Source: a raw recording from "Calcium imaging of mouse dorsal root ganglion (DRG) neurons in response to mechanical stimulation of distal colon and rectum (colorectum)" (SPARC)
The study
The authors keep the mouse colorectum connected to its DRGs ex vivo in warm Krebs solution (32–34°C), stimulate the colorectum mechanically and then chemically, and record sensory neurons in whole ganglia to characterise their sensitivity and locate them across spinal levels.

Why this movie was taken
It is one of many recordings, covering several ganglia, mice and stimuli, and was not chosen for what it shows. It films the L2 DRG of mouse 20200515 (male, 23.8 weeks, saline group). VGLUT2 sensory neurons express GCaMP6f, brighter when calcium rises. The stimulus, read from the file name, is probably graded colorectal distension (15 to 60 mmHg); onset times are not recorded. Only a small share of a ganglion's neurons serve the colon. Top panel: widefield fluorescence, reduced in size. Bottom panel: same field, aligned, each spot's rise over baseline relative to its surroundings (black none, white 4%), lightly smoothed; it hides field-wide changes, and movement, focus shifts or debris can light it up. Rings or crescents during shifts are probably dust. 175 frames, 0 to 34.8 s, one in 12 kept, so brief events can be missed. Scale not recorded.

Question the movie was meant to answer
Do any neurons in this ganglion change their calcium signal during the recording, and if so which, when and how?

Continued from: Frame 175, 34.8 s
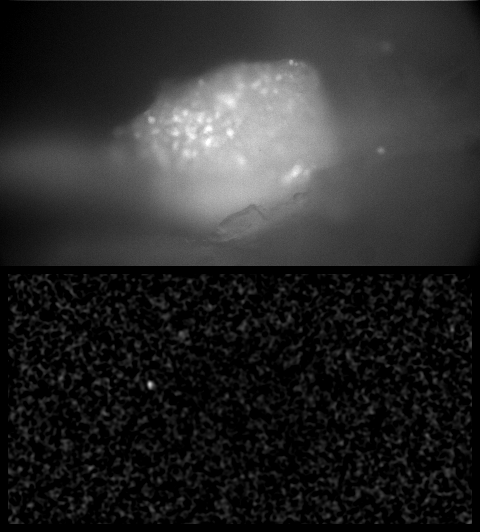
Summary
DRG neurons relay signals from peripheral endings to the spinal cord. Spikes that invade the soma open voltage-gated calcium channels, so GCaMP6f in VGLUT2 neurons brightens with firing and dims as calcium is pumped out or stored. Most of this ganglion's neurons showed no detectable change throughout. One neuron, beside the bright somata between the crowded cluster and the margin, took up calcium steeply from 4.2 to 4.8 s. It held a plateau, rose again after 7.0 s to a peak near 8.2 s, fell to half by about 9.6 s, was back at its earlier level by 10.8 s and stayed silent to 34.8 s apart from a weak trace until about 12 s. A spike train lasting a few seconds is the likeliest cause. A second candidate, the bright soma at the tapering end, brightened slowly from about 15 s to the end, gaining about 15 to 17% in light over its surroundings, with no decay. The cell neither moved nor changed width enough to explain this, so slow calcium gain or a fluorescent particle over it is likelier than drift.

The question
The movie answers this partly. Yes, one neuron convincingly changes its calcium. It is nearly absent at 0.0 s, weak until 4.0 s, strong from 4.8 s, highest near 8.2 s, at half its peak at 9.6 s and gone by 13.6 s. Its compact, round signal rises and falls while brighter neighbours do not, which movement explains poorly. The tapering-end soma also brightens, slowly and alone among the somata measured, but it never recovers and shows no separate spikes, so calcium is not proven. Weak, brief or ganglion-wide changes could be missed. Without stimulus times, the movie cannot show whether distension drove either cell.

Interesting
1. The first responder stayed above half its peak for about 5 s, with a small second step, then halved in about 1.4 s. A similar preparation used distension steps of 5 s each, and its low-threshold afferents answered all four pressures (PMC6513768), so the length fits one step but the lack of repeats does not fit a low-threshold afferent if the whole series falls within this recording. Mouse tracing also found colonic neurons mainly at other levels, with L2 not among those labelled (PMC11263295). I am fairly confident of repeated firing, but not of its cause. In the fluid-flow recording of the same field this cell shows no such bout. A synchronised pressure trace with retrograde labelling from the colon would test the link.

2. The tapering-end soma brightened for about 20 s without separate peaks, whereas single spikes in DRG somata usually give signals above 3% that fade within 1 to 2 s (PMC6513768). If it is calcium, unresolved tonic firing or slow entry or release from stores could explain it. The signal lies slightly off the soma's centre, so a particle is not excluded. A calcium-insensitive reference dye, a longer recording and tetrodotoxin (though some DRG sodium channels resist it) would help separate these.

3. The responder's neighbours did not visibly join it. After colonic inflammation, dye coupling between mouse DRG neurons rose from 0.7% to 12.1% of cells (PMC4602093); this saline-group ganglion may have little. My confidence is low from one episode, and small or shared rises could be hidden. Comparing inflamed mice, with and without gap-junction blockers, would test it.

